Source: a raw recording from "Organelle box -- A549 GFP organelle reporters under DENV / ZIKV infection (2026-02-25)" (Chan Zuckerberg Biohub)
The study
Live A549 human lung adenocarcinoma cells, each well carrying one GFP-tagged organelle marker, were imaged in 3D every 6 h on a spinning-disk confocal in two uninfected wells, a Dengue virus well and a Zika virus well. The archive pairs organelle reporters with label-free phase across these conditions.

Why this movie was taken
It is one field of the Zika virus well (D2), one of 9 fields with this marker there, and was not chosen for what it shows. Fields of one well may overlap and are not independent replicates. Left: GFP-tagged MAP1LC3B, a marker for autophagosomes, as a maximum projection that may not span the cells' whole depth (gamma 0.7, fixed contrast; brightest parts can saturate). Right: label-free phase, one plane. No channel reports which cells are infected. There are 4 frames, at 0, 6, 12 and 18 h after the first; filming began a few hours after virus was added, and the dose is not given. Scale 0.352 µm per pixel. Cells can move, divide or detach unseen between frames. Bleaching, drift and focus are uncorrected.

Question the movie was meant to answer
Do the level and distribution of GFP-MAP1LC3B, and the cells' shape and number, change over 18 h in a Zika virus-treated well, and if so how?

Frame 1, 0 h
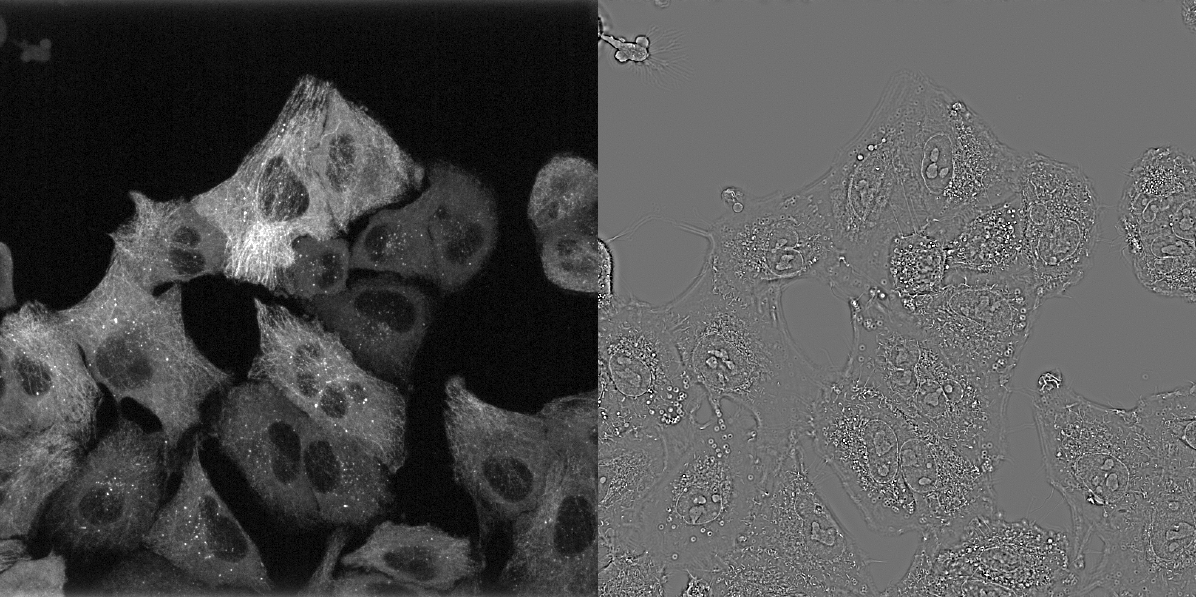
These A549 epithelial cells carry LC3B, the protein that marks autophagosomes, in two exchangeable forms. Most is soluble LC3B-I. When a phagophore forms, the ATG conjugation machinery attaches LC3B to phosphatidylethanolamine on its membrane, and the tagged protein gathers into a punctum that lasts until the autophagosome fuses with a lysosome. Puncta therefore report the balance between formation and clearance, not flux. In other work, Zika virus replicates on remodelled ER and can induce autophagy while also cleaving the ER-phagy receptor FAM134B, so puncta could rise, fall or cluster here.

At this point the cells look like a healthy, loosely confluent epithelial patch with low to moderate autophagosome content. Most LC3B is diffuse in the cytoplasm and sparser in the nuclei, with scattered small puncta, many around the nucleus. In several cells it also lies along fine filaments running to the cell edge, densest in one bright cell; these are probably microtubules, since LC3 was first identified as a microtubule-associated protein. Reporter level varies widely between neighbours, which probably reflects expression as much as autophagy. Phase shows spread cells with clear nucleoli and many granules or droplets, and only a few small rounded bodies. Nothing yet distinguishes an infected cell, and virus has already had a few hours to enter.

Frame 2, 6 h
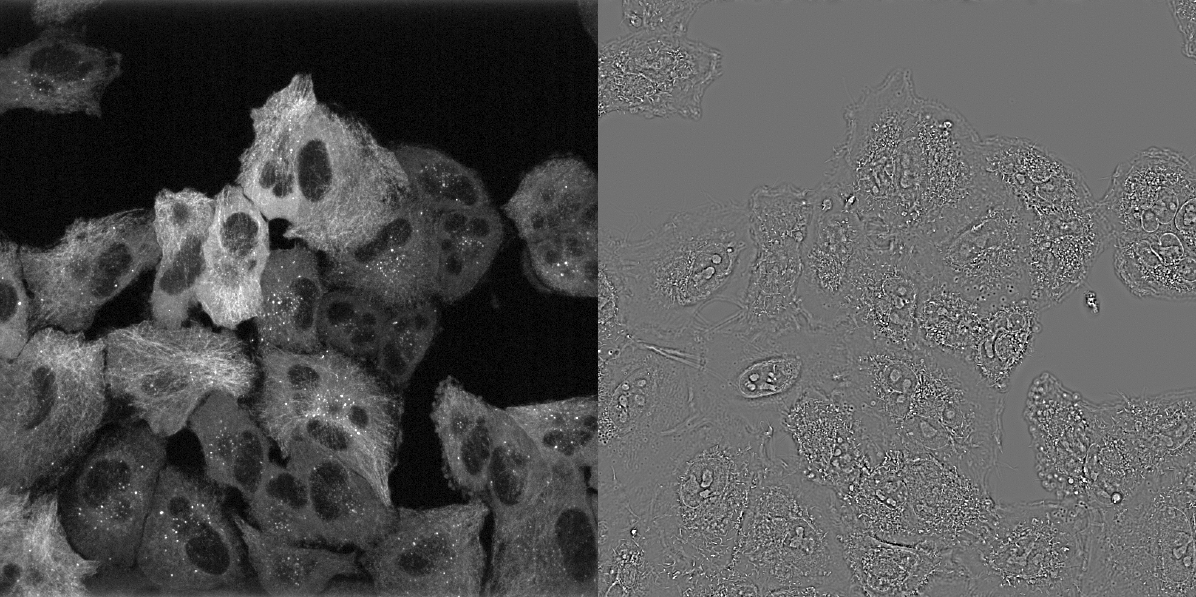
The cells' autophagosome load has hardly changed over these 6 h. Discrete puncta number about 4 per 1000 µm² of cell area, as at 0 h, although some cells carry slightly brighter ones. Many sit beside the nucleus, but this was already so at 0 h, for example in the dim cell near the free edge and in a brighter cell with several nuclear lobes. Such clustering suggests ordinary transport of autophagosomes toward the centrosome, and cannot separate more formation from slower clearance.

Several cells also show rounded zones holding less diffuse LC3B, often two to four together. These are probably mostly lobed or multiple nuclei: where phase is clear, several contain nucleoli, and similar zones were present at 0 h and occur in uninfected fields. In other work, Zika replication sites in A549 cells gather on one side of the nucleus, with a microtubule cage around both [PMC13288479], so a small factory could hide among these lobes, but nothing here singles one out.

Reporter level has no uniform trend. Filamentous LC3B persists in brighter cells, including thick bundles sweeping past the nucleus of one cell. The cells stay spread and attached, and the patch grows from about 60% to 69% of the field by movement, spreading and perhaps unseen divisions. Any infection is not yet overtly cytopathic here.

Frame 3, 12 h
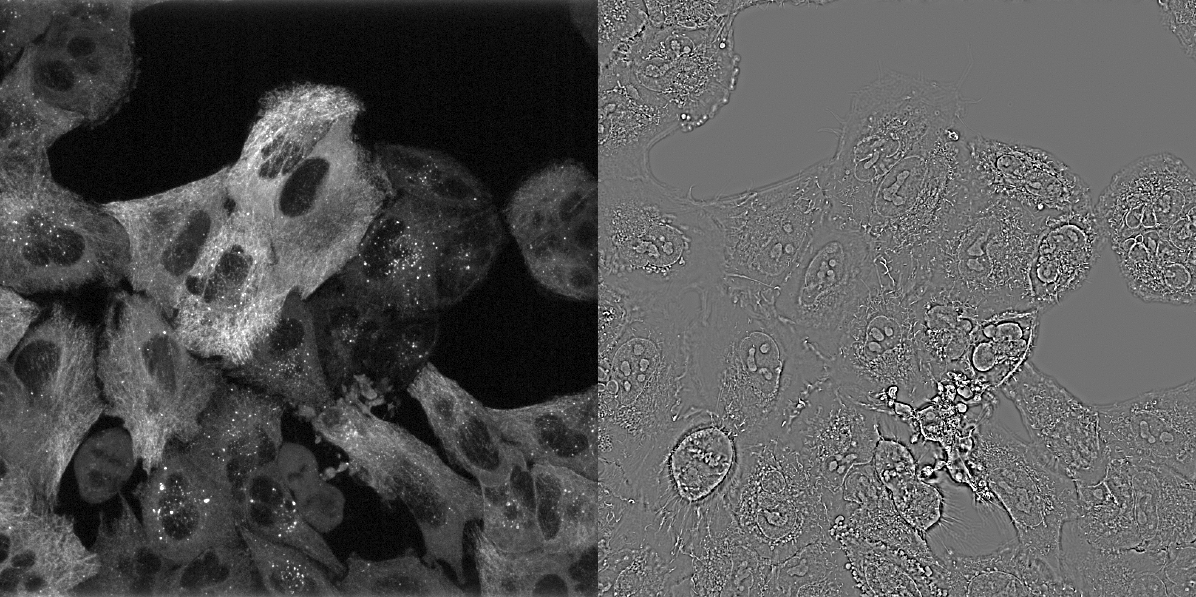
Autophagosome load now rises and diverges between cells. Puncta reach about 6 per 1000 µm², against about 4 at 6 h, and the brightest ones double in density. Several dimmer cells low in the patch carry large, bright puncta around the nucleus. This fits more autophagosome formation or slower fusion with lysosomes. The brightest cells still hold mostly filamentous LC3B, and filaments cross their nuclei: the dark lobes in the upper one contain nucleoli in phase, so they are parts of a nucleus crossed or indented by filaments.

Three neighbouring cells at the free edge have lost diffuse LC3B, one by roughly a third and the others by more. In the first, puncta brighten as the soluble pool falls, so some of that pool has probably been lipidated. The other two gain few puncta, so lower synthesis, degradation or thinning is as likely. In these two, phase shows a new change: a sharp, smooth border now surrounds nuclei and granular cytoplasm, as if the cell's organelle-rich centre had drawn together.

Refractile, blebbed fragments still holding ordinary amounts of LC3B lie among the cells, probably from a death by apoptosis; A549 cultures also lose cells spontaneously. Not all rounding is death. One smooth round cell held by retraction fibres has a dark band with chromosome-like granules along it, suggesting metaphase, and a two-lobed cell nearby is probably finishing division.

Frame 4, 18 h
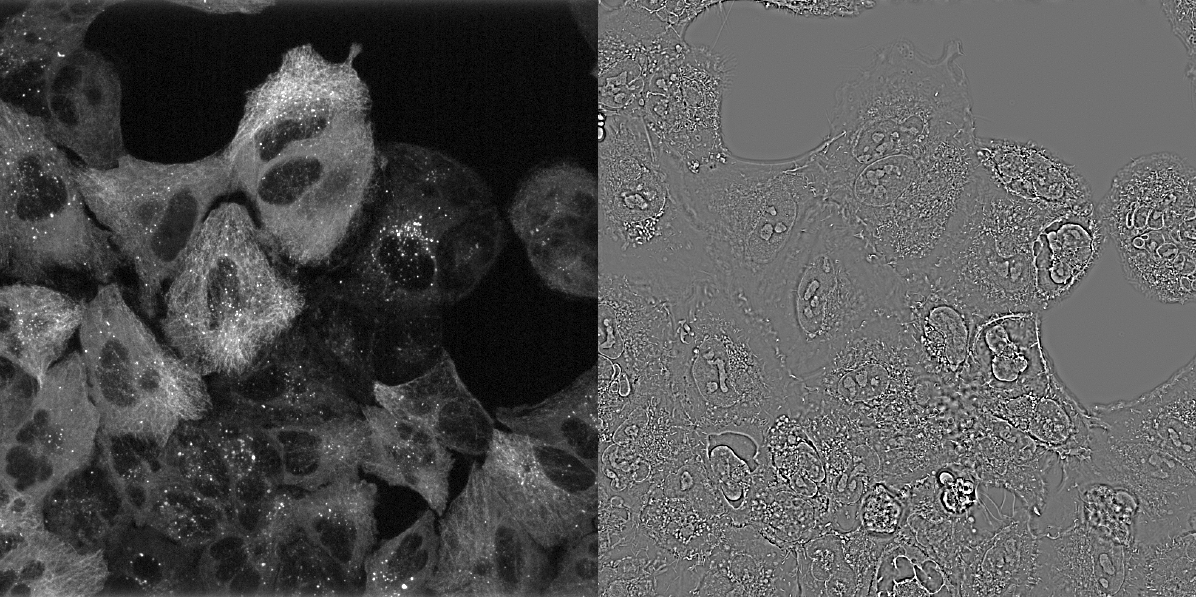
Autophagosomes keep accumulating across much of the patch. Puncta now number about 8 per 1000 µm², twice the 0 h density, and spread through the lower dim cells. One bright cell whose LC3B was mostly filamentous at 12 h now has about twice as many puncta over its nuclear region; its bright upper neighbour shows clearer puncta too, but less certainly more. In the dim cell near the free edge, puncta that were always beside the nucleus have brightened into a tight cap and ring around it, while its diffuse LC3B has fallen to about half. That is expected if dynein carries autophagosomes toward the centrosome, where lysosomes gather. Formation could be outpacing fusion, though total reporter does not rise.

The sharp phase borders seen at 12 h persist in the cells at the free edge, and similar ones appear in cells low in the patch. Some surround a nucleus with granular cytoplasm and leave clear, LC3B-poor cytoplasm outside; others look like empty smooth pockets. Zika gathers replication membranes at the centrosome inside a vimentin cage in A549 cells [PMC13288479], and also induces ER-derived vacuoles [PMC6971992], so either could contribute, but engulfed or retracting cells could look alike.

The patch remains mostly spread and attached. The 12 h fragments have largely dispersed or lie out of focus, and the metaphase-like cell is no longer round, probably having divided unseen. Several compact granular bodies with little LC3B suggest further scattered death. No label shows which of these cells is infected.

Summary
A549 cells hold LC3B in a soluble pool and a lipidated, membrane-bound pool. Puncta mark autophagosomes and reflect formation balanced against lysosomal clearance. At 0 h most LC3B was diffuse, with scattered or juxtanuclear small puncta and, in brighter cells, filaments that are probably microtubules. Little changed by 6 h; the rounded LC3B-poor zones were probably mostly lobed or multiple nuclei. From 12 h puncta became more numerous and brighter, first in dimmer cells, and by 18 h their density was about twice that at 0 h. One dim cell near the free edge drew bright puncta into a juxtanuclear cap as its diffuse LC3B fell, consistent with transport toward the centrosome. From 12 h its neighbours also lost diffuse LC3B and developed sharp borders around nuclei and granular cytoplasm, and similar borders appeared in other cells at 18 h. Meanwhile the patch spread from about 60% to 77% of the field. A metaphase-like cell and a probable late division appeared at 12 h, alongside blebbed fragments from at least one probable death; compact granular bodies followed at 18 h. Most cells remained spread and attached, so no widespread cytopathic effect developed.

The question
The movie answers this partly. LC3B distribution changes: puncta density goes from about 4 per 1000 µm² at 0 and 6 h to 6 at 12 h and 8 at 18 h, with no general shift toward the nucleus. Mean reporter level falls slightly, by about 12%, within the 7 to 18% fall in three uninfected fields, so bleaching or expression could explain it; neighbours differ strongly throughout. Most cells stay flat, with local rounding, fragments and sharp internal borders at 12 and 18 h. The patch fills in, so cell number probably does not fall, but arrival, division and loss cannot be separated at 6 h intervals. Puncta density also about doubled in two other fields of this Zika well but did not rise from 0 to 18 h in the three uninfected fields, and sharp internal borders at 18 h were common in the Zika fields and at most rare in the uninfected ones. This links both changes to the Zika well. It does not prove that virus caused them: all Zika fields share one well and infected cells are unmarked, so infection labelling and replicate wells are needed.

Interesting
First, autophagosomes accumulate from 12 h in this Zika well but not in the uninfected fields, most clearly in the dim edge cell, whose diffuse LC3B halves as its puncta brighten. Soluble LC3B may be moving onto membrane, or autophagosomes may be failing to clear. The rise is clear, its cause uncertain. Bafilomycin, a tandem RFP-GFP-LC3 reporter and viral NS3 or dsRNA staining would test it.

Second, LC3B lies along filaments mainly in bright cells, in uninfected fields too. This probably reflects microtubule binding favoured by high expression, which makes puncta harder to compare between cells. I am fairly confident of the pattern. Tubulin co-imaging, nocodazole, a lipidation-deficient G120A mutant and endogenous LC3B staining would test it.

Third, sharp smooth borders appear in phase at 12 and 18 h, without an obvious LC3B rim. Several surround a nucleus with granular cytoplasm, as if organelles had drawn inward, perhaps within the vimentin cage known from Zika-infected A549 cells [PMC13288479]; others could be ER-derived vacuoles [PMC6971992], macropinosomes or engulfed cells. Their timing is clear, their identity of low confidence. Vimentin, ER and lysosome markers, dextran uptake and viral staining would distinguish these.

